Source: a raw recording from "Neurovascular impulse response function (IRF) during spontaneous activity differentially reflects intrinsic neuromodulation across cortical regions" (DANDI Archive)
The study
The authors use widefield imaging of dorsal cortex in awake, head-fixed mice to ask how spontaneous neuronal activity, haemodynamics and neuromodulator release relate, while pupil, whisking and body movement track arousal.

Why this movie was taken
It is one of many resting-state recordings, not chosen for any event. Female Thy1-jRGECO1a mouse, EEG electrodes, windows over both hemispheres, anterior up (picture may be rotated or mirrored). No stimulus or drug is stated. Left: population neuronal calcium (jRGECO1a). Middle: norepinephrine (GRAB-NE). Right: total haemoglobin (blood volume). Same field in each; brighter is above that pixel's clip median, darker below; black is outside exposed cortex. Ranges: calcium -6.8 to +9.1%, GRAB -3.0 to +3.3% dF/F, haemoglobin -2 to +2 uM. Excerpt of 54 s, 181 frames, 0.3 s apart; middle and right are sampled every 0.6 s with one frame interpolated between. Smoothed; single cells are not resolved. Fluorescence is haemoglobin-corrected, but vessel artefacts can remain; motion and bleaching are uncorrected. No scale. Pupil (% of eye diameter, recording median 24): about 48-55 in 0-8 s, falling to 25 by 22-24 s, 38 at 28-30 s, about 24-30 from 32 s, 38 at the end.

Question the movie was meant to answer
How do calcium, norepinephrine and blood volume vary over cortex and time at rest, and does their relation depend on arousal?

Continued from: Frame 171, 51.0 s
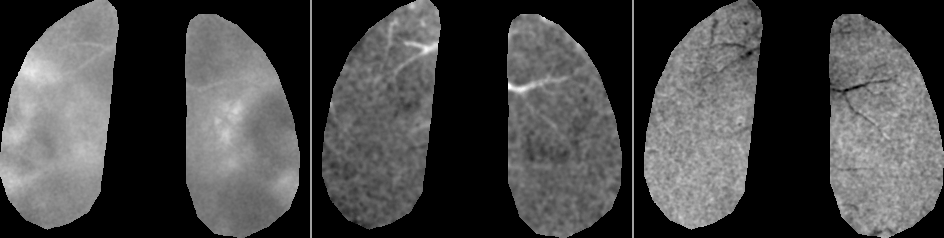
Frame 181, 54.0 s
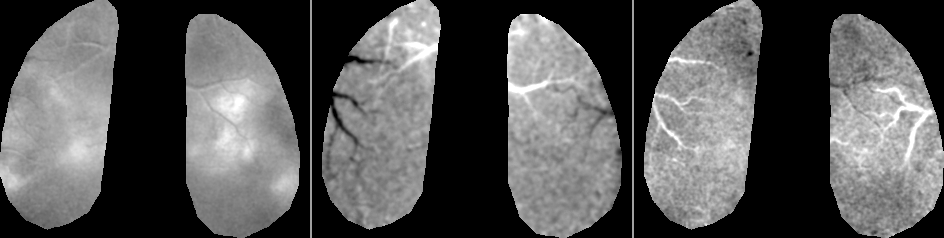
Pyramidal populations fire two strong central bursts, and the pial arteries answer with the clearest neurovascular response so far. Calcium peaks near 51.6 s and again near 53.1 s in mirrored central patches, moderately stronger in one hemisphere, with posterolateral partners on both sides; averaged over each hemisphere the bursts are similar. Both subside within about a second, but central calcium stays well above median to 54.0 s and no silence follows, unlike after earlier lateral bursts. Shared rhythmic drive or repeated movement is likely, since body movement is at its highest average of the clip.

Tortuous, branching vessels, probably arteries, stand out by 52.2-52.5 s, within about a second of the first burst. In the hemisphere with the stronger patch, fine branches over active cortex have made over half of their rise by 52.2 s, but the lateral trunk feeding them under a third. Both peak near 53.4 s and ease by 54.0 s, while the other hemisphere's arteries keep filling. This order fits dilation conducted upstream from active tissue, as reported in other work (PMC7481125). Central tissue fills almost equally on both sides while anterior cortex stays near or below median, so this is regional hyperaemia rather than a global swing.

GRAB-NE rises across both hemispheres despite this filling and the pupil rewidens, so renewed norepinephrine release is plausible, though movement could contribute. One hemisphere's filled arteries darken strongly in GRAB-NE, so residual absorption probably dominates there.

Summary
Pyramidal populations, reported by jRGECO1a, fire in shifting regional patterns, often roughly mirrored between hemispheres as expected of shared callosal or thalamic drive. GRAB-NE and blood volume vary more diffusely. With the pupil wide (0-8 s), GRAB-NE and haemoglobin swung oppositely about every 2.4 s, too fast for release, clearance and constriction alone, so movement or residual absorption probably contributes. Central and posterior cortex fired together at 5.1 s; lateral and frontal bursts at 7.5 and 11.1 s ended in troughs. As the pupil constricted, lateral bursts at 13.8 and 14.7 s led to near silence in anterolateral cortex (15.6 s) and a rebound. Broad activation at 25.2-26.1 s, with more body movement, came with lateral arterial filling and was followed by further pupil widening. Lower arousal then brought alternating lateral firing and silence (31-50 s). Central bursts at 51.6 and 53.1 s, again with movement, were followed by arterial filling as the pupil rewidened.

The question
This movie answers it partly. Calcium has regional patterns that change within 0.3-1 s, GRAB-NE is nearly uniform apart from vessels and fixed rings, and blood volume mixes both. GRAB-NE and haemoglobin are inversely related overall (r about -0.5), clearly in anterior cortex and throughout one hemisphere, weakly in the other's central and posterior cortex; at 54.0 s both are raised. A norepinephrine-insensitive sensor in another mouse also fluctuates fast, but follows blood about seven times less steeply, so residual absorption alone probably does not produce the inverse relation. Central cortex shows ordinary coupling: its blood volume, relative to the whole field, follows its calcium by about 0.6-1.2 s (r about 0.65), whereas lateral cortex shows none above chance. Strong calcium occurs with low GRAB-NE at 25.2 s and raised GRAB-NE at 54.0 s, so firing does not require a norepinephrine surge. Slow averages do track arousal: calcium follows whisking, movement and pupil (r about 0.8, 0.7, 0.6) and GRAB-NE follows pupil (about 0.6). Whether arousal changes the coupling is unresolved: the inverse relation holds with wide and narrow pupils, and the clip holds one main arousal decline.

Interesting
1. The same central and posterolateral network fires at 25.2 and 51.6-54.0 s (maps correlate at about 0.75-0.87, against 0.5 for the most similar 5% of frame pairs), and in part at 5.1 s. Each time body movement and whisking are raised, so it may mark movement or arousal onset. Recurrence is clear; meaning is uncertain. Test: find the motif across recordings and align it to whisking, pupil and EEG.

2. Lateral arteries fill in both hemispheres by 54.0 s, as expected because the central patches are almost synchronous across the midline. The puzzle is that strong lateral bursts bring little matching local blood volume. Different arterial supply, or different suppression after firing, might explain it. The regional contrast is clear here, the mechanism a guess. Test: two-photon arterial diameter during optogenetic activation of central or lateral cortex, with and without adrenergic blockade.

3. Lateral bursts usually end in anterolateral silence within about a second (7.5, 14.7, 37.5, 45.9 s), at high and low arousal, but the central bursts at 5.1, 26.1, 51.6 and 53.1 s do not. This suggests recruited inhibition or withdrawn thalamic drive specific to the lateral network, rather than only a low-arousal down-state. Confidence is moderate, because movement could contribute. Test: electrophysiology with interneuron imaging, and a calcium-insensitive fluorophore as control.

